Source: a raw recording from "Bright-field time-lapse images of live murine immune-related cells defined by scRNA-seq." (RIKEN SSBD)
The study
The depositors filmed single live mouse cells in bright field, then isolated them with an automated cell picker and profiled them by single-cell RNA sequencing, which gave each cell its type. One set covers three cell lines; the other covers primary peripheral blood mononuclear cells (CD4+ T, CD8+ T and B cells).

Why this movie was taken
It is one of many recordings in the blood-cell set, pairing a cell's appearance over time with its sequenced type. This cell was typed as a primary CD8+ T cell. Mouse strain is not given; no treatment, stimulus or control is recorded; medium, temperature and substrate are unknown. Imaging: Nikon Ti2-E inverted microscope, 20x objective, one focal plane, 30 frames 1 min apart (0 to 29 min). Grey levels are optical contrast and depend on focus; there is no reporter. The single panel is a 32 x 32 µm crop, enlarged 4x (0.08 µm per pixel as shown; original sampling 0.32 µm), with fixed contrast and no frames dropped or averaged. The crop appears re-centred on the cell in each frame (inferred), so travel across the dish cannot be read, and neighbours or debris may shift with it. Any other cell in view is of unknown type.

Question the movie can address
What do the shape, outline and internal texture of this cell look like over 29 min, and do they change?

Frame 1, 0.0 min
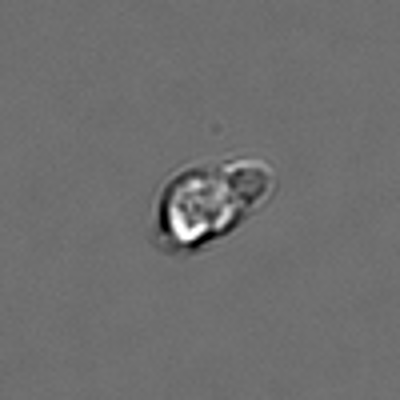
This small, resting-sized lymphocyte, typed by sequencing as a CD8+ T cell, is already polarised or deformed rather than round. A blood T cell is mostly nucleus, wrapped in a thin cytoplasm and an actomyosin cortex beneath the membrane. In other work, such cells change shape within minutes: actin polymerisation pushes out a front, myosin II contraction squeezes the rear into a uropod, and where the membrane detaches from the cortex, pressure inflates a bleb. This shape change lets CD8+ T cells crawl through tissue and scan other cells for antigen. With no stimulus recorded, the movie can only ask how stable the outline and texture are over half an hour.

Here the main body, roughly 6–7 µm across, has a mottled interior, probably nucleus with crowded organelles, and a strongly refracting margin at the end away from a smooth lobe about 3–4 µm wide. The lobe's weak, even contrast suggests thin or organelle-poor cytoplasm, and it joins the body at a slight neck. It could be a pseudopod, a bleb or a small adherent cell or fragment; one frame cannot decide. A faint tuft at the opposite end may be a trailing tail, but front and rear remain guesses until the lobe's behaviour is seen.

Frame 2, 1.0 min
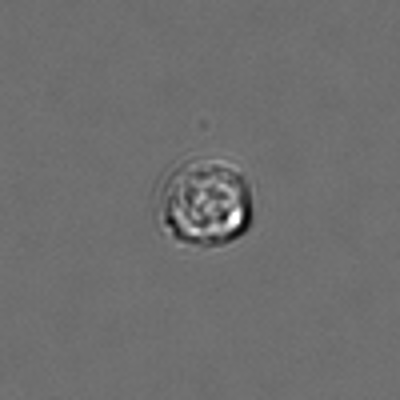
The T cell has rounded up within one minute: the lobe and neck are gone, and an almost circular cell about 7 µm across remains. The rounded outline is roughly as large as body and lobe together, and no separate fragment lies nearby. This makes an adherent neighbour or fragment less likely and supports a protrusion of the cell itself, although a detached piece could have left between frames.

Cortical tension from actomyosin probably restored the sphere as the protrusion lost its support. Relative to the faint speck beside the cell, the end opposite the lobe advanced more than the lobe's tip withdrew. If the speck is fixed, the body partly flowed into the lobe, making that side the likelier front. Pseudopod and bleb both remain possible.

Mottling now fills most of the cell, probably nucleus and surrounding organelles, though rounding also changes focus. A small notch near the former tuft may be a tail remnant.

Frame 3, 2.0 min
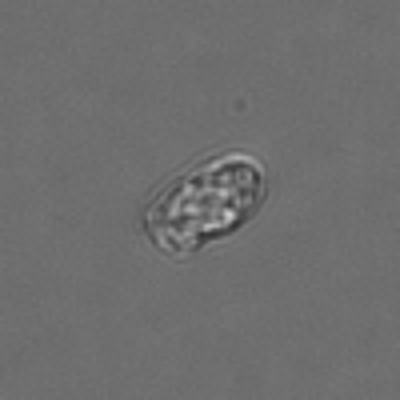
The T cell has repolarised within a minute, stretching from a sphere 7–8 µm across into an oblong about 10–11 µm long and 6 µm wide. Its projected area rises only modestly, so this is mainly redistribution of cell contents, probably actin-driven extension at one end with myosin tension narrowing the flanks.

Measured against the speck, if that is fixed, the end on the notch side advanced about 4 µm while the opposite end withdrew about 2 µm, so the body probably moved too, by about 3 µm. This end is weakly contrasted, with a shoulder where it meets the body, as expected of a new pseudopod. That weakens my earlier reading of the notch as a tail remnant and of the former lobe's side as the front; the cell may have reversed its axis.

Small round structures, perhaps vesicles or mitochondria, now lie at the opposite end. Crawling T cells often carry organelles behind the nucleus, so this could be the rear. The softened rim contrast suggests flattening, though focus could contribute.

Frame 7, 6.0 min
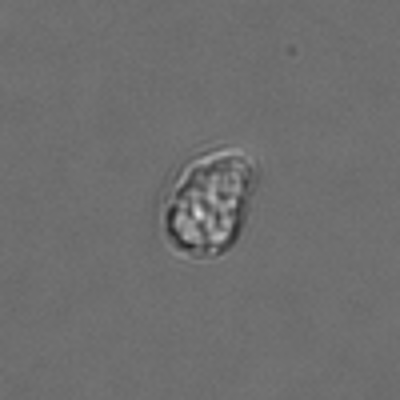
The T cell abandons one protrusion, rounds up, then repolarises along nearly the same axis and seems to crawl. By 3 min the pseudopod seen at 2 min has withdrawn to a small ragged tuft, and at 4 min the cell is a near-sphere about 7–8 µm across, probably as cortical tension overcame weakening actin support. By 5 min a granular lobe about 3 µm wide extends from the same side, joined by a neck. Measured against the speck, if it is fixed, the body moves little until 4 min, then advances nearly 6 µm by 6 min.

In the last minute the lobe's tip holds or gains ground while the opposite end follows, leaving a pear shape with its broad end leading. The body has therefore probably flowed into the lobe, supporting this end as the front and the tapering end as a contractile rear. The lobe's granularity suggests organelles entered it; bleb-driven extension remains possible.

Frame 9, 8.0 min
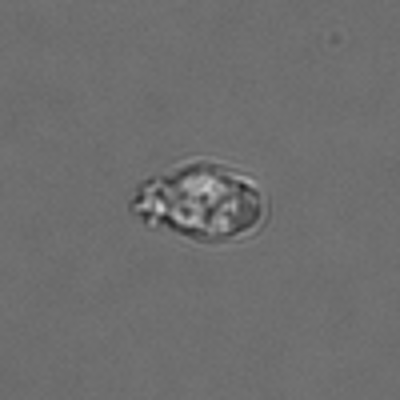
The T cell runs through another rounding and repolarisation, this time along a turned axis, and keeps travelling. By 7 min the pear has become a near-sphere about 7 µm across with a faint, ragged tuft on one flank. By 8 min the cell is about 10 µm long and 6 µm wide, and a knobbly, neck-bounded protrusion about 3 µm long stands where the tuft was.

The speck and the faint background texture shift together, so both can serve as a fixed frame. In it, the protrusion's tip gains about 1.5 µm, then 4 µm, while the opposite end barely moves until the last minute, then follows by about 2.5 µm. That pattern fits extension first, probably by actin or small blebs, with myosin-driven retraction after; a cell merely carried along would move both ends together.

The knobbly end is therefore the front, although its shape suggests the reverse: a necked, knobbly end resembles a uropod, and the opposite end carries a smooth, organelle-poor cap like a young pseudopod. Outline alone misleads here. Mottled contents, probably nucleus and organelles, fill the middle.

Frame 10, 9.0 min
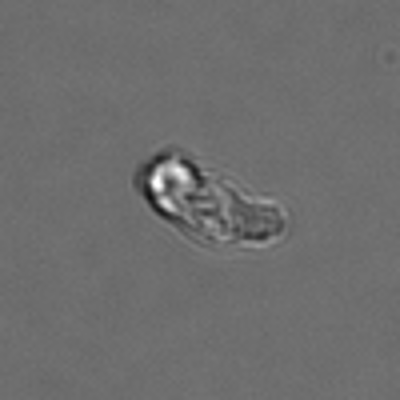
The T cell elongates further instead of rounding up, and its two ends become sharply different as it advances. It now reaches about 12–13 µm. The smooth cap seen at 8 min has become a weakly contrasted lobe about 4 µm wide, while the knobbly protrusion has given way to a rounded, strongly refracting bulge. The bulge is probably thicker or lifted off the substrate, though focus could add contrast; the lobe is probably flatter and organelle-poor. Mottled and ridged contents lie between them, perhaps a nucleus deformed as the cell stretches. The shape closely repeats the arrangement at 0 min.

Relative to the speck and the background, the bulged end advances 4–5 µm and the lobe's tip follows by 2–3 µm. The bulge is therefore the front and the lobe a drawn-out rear, probably lagging because it still adheres or because myosin has not yet gathered it in.

The body has moved about 16 µm since 1 min, most of it since 4 min, at roughly 2–2.5 µm per minute. Polarised naive T cells crawling on ICAM-1 with CCL21 move much faster, about 14 µm per minute (PMC10562802), so traction or polarity here is probably weak.

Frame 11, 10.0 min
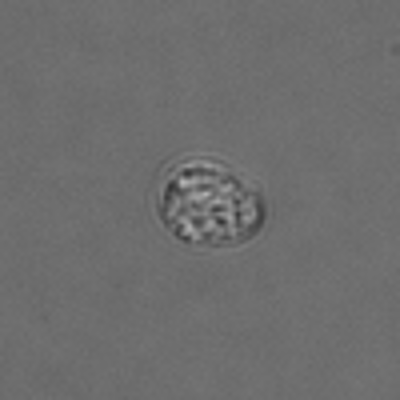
The T cell collapses its long, two-ended shape within a minute and becomes a slightly oval cell about 8.5 by 7 µm, repeating the 0-to-1 min transition. The lobe is drawn in, leaving only a smooth crescent and a shallow notch on its side. The opposite bulge also disappears. Measured against the speck and the background, both ends withdraw by about 2 µm and the body's centre shifts less than 1 µm, so the cell shortens around its middle and its advance pauses. That fits cortical actomyosin tension restoring the sphere once protrusion or adhesion fails.

Mottling now spreads through almost the whole cell, probably as the nucleus relaxes and organelles redistribute. The bulge's strong contrast is lost, consistent with a more even thickness, though focus could contribute.

The cell has been compact at 1, 3–4, 7 and now 10 min, so rounding recurs, but at uneven intervals. One-minute sampling could also hide faster changes, so this is not evidence for a regular cycle.

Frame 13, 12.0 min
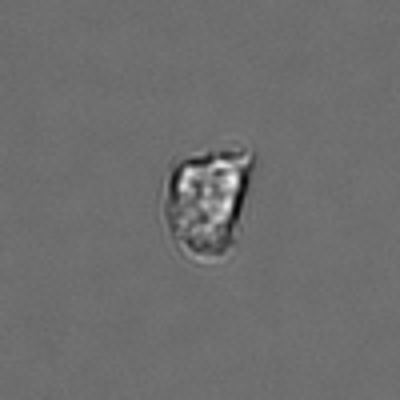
The T cell pauses near round, then repolarises along an axis turned steeply from the previous one and moves off. At 11 min it is still about 8 by 7 µm, with a roughly 6 µm dark-rimmed, mottled compartment, probably the nucleus, and a thin, ragged cytoplasmic crescent on one flank, perhaps where the cortex was ruffling or blebbing. Its body has moved less than 1 µm. By 12 min it is about 9–10 by 6–7 µm, so symmetry breaks within a minute.

One end is now blunt, with straight, strongly refracting sides meeting at a short spike; the other is rounded, weakly contrasted and granular. Measured against the background texture, the blunt end advances 3–4 µm and the rounded end follows by about 2 µm, so the blunt end leads and the granular end is the rear. The spike, at the leading corner, is more likely a young protrusion than a retraction fibre, though it could mark a remaining contact.

The straight margins suggest a cortex under tension; greater thickness or defocus could add to their contrast. The body moves about 3 µm in this minute, resuming the travel that paused at 10 min in a new direction.

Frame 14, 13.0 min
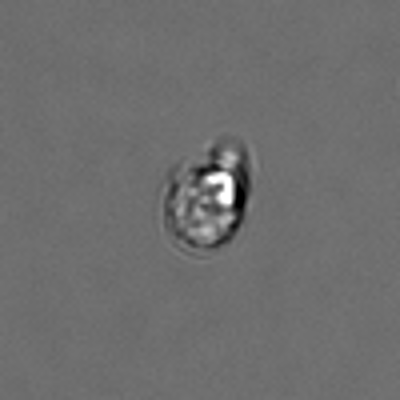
The T cell stops advancing and reshapes its leading corner, where the spike stood at 12 min, into a necked lobe while the rest of its body rounds up. The lobe is about 3 µm wide and 2.5 µm long, smooth and weakly contrasted apart from one bright spot at its base. Against the background, the body's centre moves only about 0.3 µm and the lobe's tip gains less than 1 µm, while a neighbouring shoulder and the opposite end each draw in by about 1 µm. The lobe therefore comes at least as much from the body drawing back as from outgrowth.

Pressure from a contracting cortex probably drove cytoplasm through a local weak point, as in a bleb, though actin could also maintain this protrusion. In T cells with reduced Arp2/3 activity, leading-edge blebs average about 3 µm across (PMC7028084), so the size is compatible. The spike at 12 min was probably its start, although a knob-like uropod remains possible.

The opposite end loses its weakly contrasted, granular margin and gains a smooth, dark rim, consistent with that side retracting and thickening. Very strong refraction beside the neck suggests nucleus or organelles crowded there, but focus may exaggerate it.

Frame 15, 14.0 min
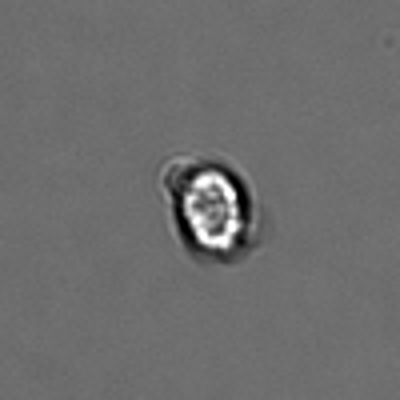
The T cell shifts almost 5 µm in one minute, away from its necked lobe, and contracts into a compact oval about 8 by 6.5 µm. Both ends move by 4–5 µm against the background, reversing the advance of 12 min. The necked lobe is gone, and a smaller cap, about 2 µm wide, bulges from the trailing shoulder; it may be a new bleb or, if the cell rotated, the old lobe shrinking.

A strongly refracting band now rings the whole cell, where at 13 min it was confined to the area beside the neck. The cell has probably become taller or partly lifted off the substrate as its cortex tightened. Focus alone could produce the ring but not the displacement, and the ring need not mean organelles moved to the edge.

Moving as one compact piece fits loss of adhesion and passive drift better than crawling: in two other recordings of this set, round cells are carried steadily at about 7–9 µm per minute in a similar direction. Naive T cells grip even ICAM-1 only intermittently (PMC10562802). Active crawling is not excluded. A faint skirt with a short wisp on the leading side may be thin cytoplasm still touching the substrate.

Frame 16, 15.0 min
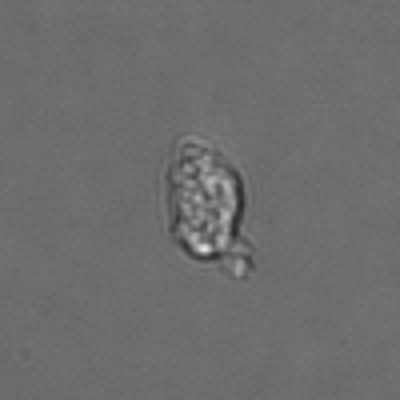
The T cell keeps moving the same way, by almost 5 µm, while stretching its compact body to about 10 by 6 µm, with a ragged appendage adding 2–3 µm at the leading end. On the trailing side, where the small cap was, a broader, weakly contrasted, granular lobe now stands.

Against the background, the end bearing the appendage advances by 4–6 µm and the lobed end follows by about 3 µm. The appendage is therefore on the advancing side. Its irregular, split outline suits a ruffling protrusion or membrane reaching the substrate, rather than a tail from which the body pulls away, although a clinging fragment or debris is possible. The lobe trails; if it is the cap enlarged, cytoplasm and small organelles probably flowed into it, or it is being drawn out because that end now grips.

The strong refracting ring has gone and fine mottling fills the body. The cell has probably flattened back onto the substrate, though refocusing could do the same, and organelle relocation to the edge now looks unlikely. Because both ends still moved, active crawling and drift held back by a gripping rear remain hard to separate.

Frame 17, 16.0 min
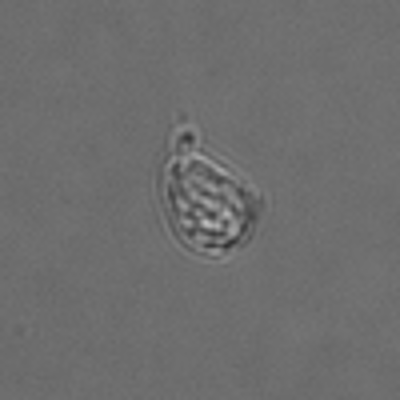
The T cell slows almost to a halt and reorganises both ends within a minute. The ragged appendage is gone, and that end is now broad and smooth. The granular lobe at the opposite end has given way to a narrow knob about 2 µm across, set on a tapering body roughly 9 by 6.5 µm. The appendage has probably been resorbed or overrun, since no fragment lies nearby, though one could have left between frames.

Against the background and a faint speck, the broad end advances about 1 µm, filling the place of the appendage, while the shoulder beside the knob withdraws by 2 µm or slightly more and the knob's tip stays within about 1 µm of the old lobe's tip. The knob is therefore best read as what remains of the trailing lobe, a uropod or a tether left behind as myosin gathers the body off it. A new bleb there is less likely, because its tip did not advance. A faint spot beyond it may be a residual attachment.

The straight flank beside the knob suggests cortical tension. The mottling has become ridged, perhaps from a compressed nucleus, but the softer rim suggests focus has changed too.

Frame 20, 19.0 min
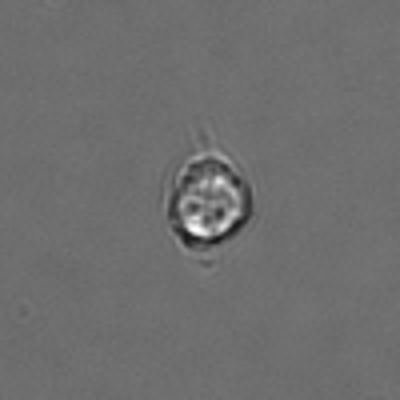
The T cell rounds its body, lengthens the narrow knob into a tail-like process, then shifts its body away, leaving only a faint wisp of that process in view. The body is about 7 µm across by 17 min and moves less than 1 µm until 18 min, when the process is about 4 µm long and 1–1.5 µm wide. The process tip gains about 2 µm from 17 to 18 min, so a body pulling away did not create this length. Actin-driven growth or a uropod squeezed longer by myosin fits better, though the tip may have swung into focus.

By 19 min the body has moved about 2.6 µm away from the process, the same way it slid at 14–15 min, with a dark rim and bright interior that suggest a taller, contracted or lifted cell. The process is not seen where it stood: it may have shortened with the body or tilted out of focus. Either way that end trails, as expected of a rear or of a tether on a body loosened from the substrate. A small bump appears at the opposite end.

The dark interior spots could be mouse heterochromatin clusters or organelles, but defocus could create this pattern.

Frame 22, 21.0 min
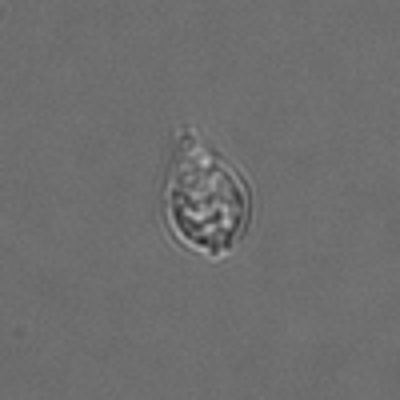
The T cell settles back toward its narrow process, which shows again, and then draws it into a broader taper. From 19 to 20 min the body returns by about 1.5 µm toward the process, now about 4 µm long on a near-round body with its tip within about 1.5 µm of where it stood at 18 min. The excursion and return fit a body held by an anchored process; the process was probably partly out of focus at 19 min, although quick shortening and regrowth are possible. By 21 min the two have merged into a teardrop roughly 10–11 by 6.5 µm.

Small granules now occupy the taper, while ridged texture, probably the folded or squeezed nucleus, fills the broad end. In chemokine-polarised mouse CD8+ T cells, endo-lysosomes gather at the uropod (PMC13503823). From 20 to 21 min, however, the broad end creeps about 1 µm toward the process as its tip shortens by about 1 µm. Cytoplasm has therefore probably flowed into its base under cortical myosin tension, so the taper shows no advance away from that end.

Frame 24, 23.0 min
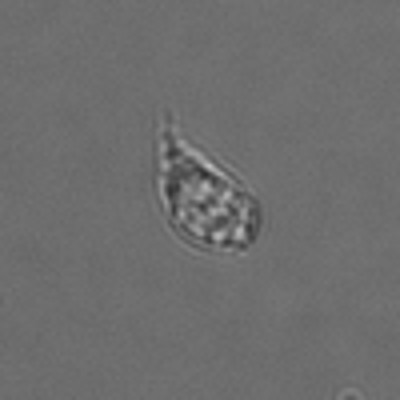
The T cell first gathers its contents back out of the taper, then stretches away from its process, which looks like a persistent uropod or tether. By 22 min the body is near-round, about 7 µm across, with the process standing out again, 3–4 µm long and about 1.5 µm wide. Cytoplasm that entered the process base by 21 min therefore did not become a lasting advance. The tip and the body each move less than 1 µm.

By 23 min the cell is about 12 µm long, with nearly straight flanks converging on the drawn-out process and a broad, blunt opposite end. Against the background, the broad end advances about 3 µm and the process tip follows by about 1 µm. This suggests cortex under tension between an anchored rear and an extending front, probably with myosin at the rear. Because the stretch points the same way as the slide at 14–15 min, drift pulling on a tethered body could contribute. The process has lasted since it was a knob at 16 min, longer than earlier lobes.

The ridges have become scattered mottling, perhaps because the nucleus relaxed as the body rounded, or because focus changed.

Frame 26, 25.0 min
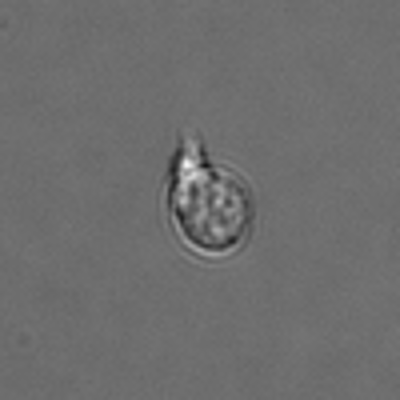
The T cell recoils toward its narrow process, then shortens and thickens it. By 24 min the broad end has withdrawn about 3.5 µm while the process end has moved out by about 2.5 µm, returning the body to within 1 µm of its 22 min position. The blunt, straight-sided end of 23 min is now a smooth curve, with the body about 7 µm across. Cortical tension has probably outlasted whatever held that end extended, and the whole stretched cell has sprung back as if on an anchor. The early straightening therefore did not become a sustained advance.

Total length falls from about 12 to 11 and then 10 µm, and the process becomes a stub about 2 µm wide. Its tip draws in by about 1 µm from 24 to 25 min while the broad end hardly moves, which fits myosin-driven shortening of a rear without forward crawling. Round granules gather at the process base at 24 min, separate from the mottled, probably nuclear region, which supports a uropod.

The strongly refracting base at 25 min may be thickened or tilted off the substrate, but focus could contribute and could hide part of the tip.

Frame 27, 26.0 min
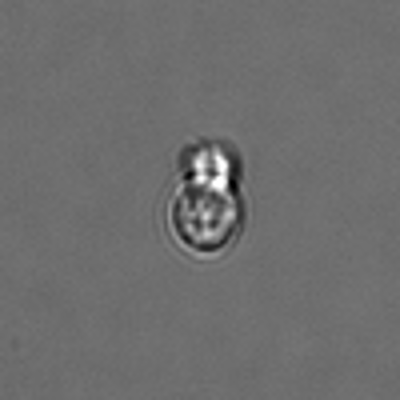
The T cell replaces its narrow process with a broad, knobbly lobe, about 5 µm wide and 3.5 µm long, separated from the body by a waist. The body shrinks from nearly 7 to just under 6 µm across, so cortical contraction has probably squeezed cytoplasm into this end, swelling it through blebs. Actin-driven ruffling, or a uropod bunching up as it retracts, could look similar.

Against the faint speck, if it is fixed, the tip and the opposite end each move in by less than 0.5 µm, while the lobe's centre shifts sideways by about 2 µm onto the body's axis. The cell has therefore redistributed its contents with little travel. This weakens my 23 and 25 min case for a persistent uropod: the end is not fixed as a tail and might yet become a front.

Very strong refraction in the lobe suggests thick, perhaps lifted cytoplasm, although focus may exaggerate it. The mottled, probably nuclear region remains mostly in the rounded body behind the waist.

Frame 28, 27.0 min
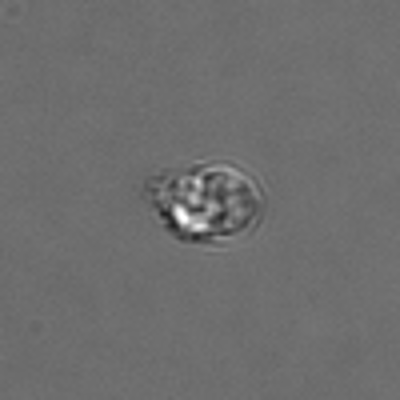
The T cell turns its long axis by roughly a quarter turn within a minute, dissolving the waist to become an oval about 8.5 by 6 µm, with a ragged fringe adding about 1 µm at one end. Against the faint speck, if it is the same one and fixed, the rounded body hardly moves: the lobed side withdraws by about 3.3 µm while the neighbouring flank extends by about 3.5 µm. Either the lobe swung around the body, or actomyosin drew it in while cortical pressure or actin growth opened a new protrusion beside it. One-minute sampling cannot separate these, and cell rotation could contribute.

Small round granules fill the ragged half, while coarser mottling, probably the nucleus, stays in the smooth half. Strong refraction is now confined to one flank near the fringe, perhaps a remnant of thick cytoplasm, though focus could matter. The lobe therefore did not become a front along its 26 min axis, and polarity remains labile.

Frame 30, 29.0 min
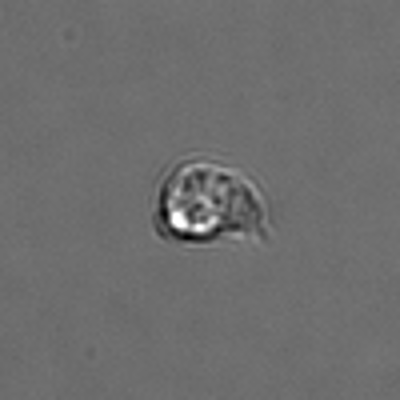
The T cell rounds up and then repolarises while its body travels, so it crawls again after about ten minutes nearly in place. Two faint specks keep the same spacing and shift with the background texture, so they serve as a fixed frame. In it, the body moves almost 5 µm in two minutes, toward the ragged, granule-filled side of 27 min.

By 28 min the smooth side has pulled in by about 2 µm, leaving a near-round cell about 7 µm across with a small tuft on its forward flank. By 29 min the leading side gains another 3 µm, and a weakly contrasted wedge ending in short wisps trails behind. Actin growth or pressure probably drives the front, while myosin draws in a thin rear still attached by retraction fibres. The travel does not follow the slide of 14–15 min, so passive drift is unlikely to explain it.

Granules and ragged margins therefore do not reliably mark the rear. The strongly refracting front may be thick or lifted, though focus contributes. Over 29 min the cell ended about 23 µm from its start by a winding path of runs, a slide and a long halt, with short-lived polarity.

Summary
This CD8+ T cell never settled into one shape: it repeatedly polarised, collapsed toward a sphere and polarised again. In other T cells, actin growth or cortical pressure extends the front while myosin II contracts the rear; those molecules were not seen here. Although the crop follows the cell, specks and background texture reveal its travel. From 1 to 9 min it crawled about 16 µm, mostly by extending one end and then drawing in the other, reaching 12–13 µm long at 9 min before shortening to an oval at 10 min. Compact stages also came at 1, 3–4, 7 and 10–11 min. It advanced about 3 µm in a new direction at 12 min, then moved almost 10 µm back between 13 and 15 min, at first compact and strongly refracting, probably as it lost its grip. From 16 to 25 min it stayed within about 1 µm overall, apart from brief excursions, while a knob grew into a narrow process, probably a uropod or tether. A broad lobe replaced it at 26 min, the axis turned by a quarter turn at 27 min, and the cell moved off again, almost 5 µm by 29 min.

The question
The movie answers clearly for shape and outline, and partly for texture. The cell ranged from near-round, 7–8 µm across (1, 4, 7, 11 and 28 min), to stretched, about 12–13 µm long (9 and 23 min). Its margin carried smooth lobes (0, 9 min), a small cap (14 min), a knob or narrow process (16–25 min) or trailing wisps (29 min), often changing within a minute. The mottled interior, probably nucleus and organelles, also changed: ridged at 9 and 16 min, ringed by strong refraction at 14 min, evenly granular at 23 min. Focus and cell height could produce much of this, so texture changes do not prove that organelles moved. Travel identified front and rear at several times, and shape often misled: a knobbly end led at 8 min and a smooth lobe trailed at 9 min.

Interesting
1. The cell polarised, ran and stopped with no stimulus recorded, whereas unstimulated naive mouse CD8+ T cells are roughly circular (PMC13503823). It may have met a cue in the medium, or adhere too weakly to keep polarity; I am confident of the shape changes and travel but not the cause. Filming every few seconds on ICAM-1 or with CCL21, against an uncoated, chemokine-free control, would test this.

2. The narrow process coincided with the long halt, and the body twice moved 2–3 µm away (19 and 23 min) and came back within a minute. It may anchor a body loosened from the substrate as well as being a uropod; I am moderately sure. Reflection interference imaging of adhesion, with gentle flow reversed and with labelled ERM proteins and myosin II, would separate the two.

3. The interior was ridged in the stretched cell at 9 min, most clearly ridged in a moderately tapered cell at 16 min, and evenly mottled at 23 min when it was again stretched. Ridging therefore does not simply follow elongation; nuclear folding may depend on local compression, but confidence is low because focus varied. A DNA dye with fast z-stacks would separate nuclear folding from defocus.

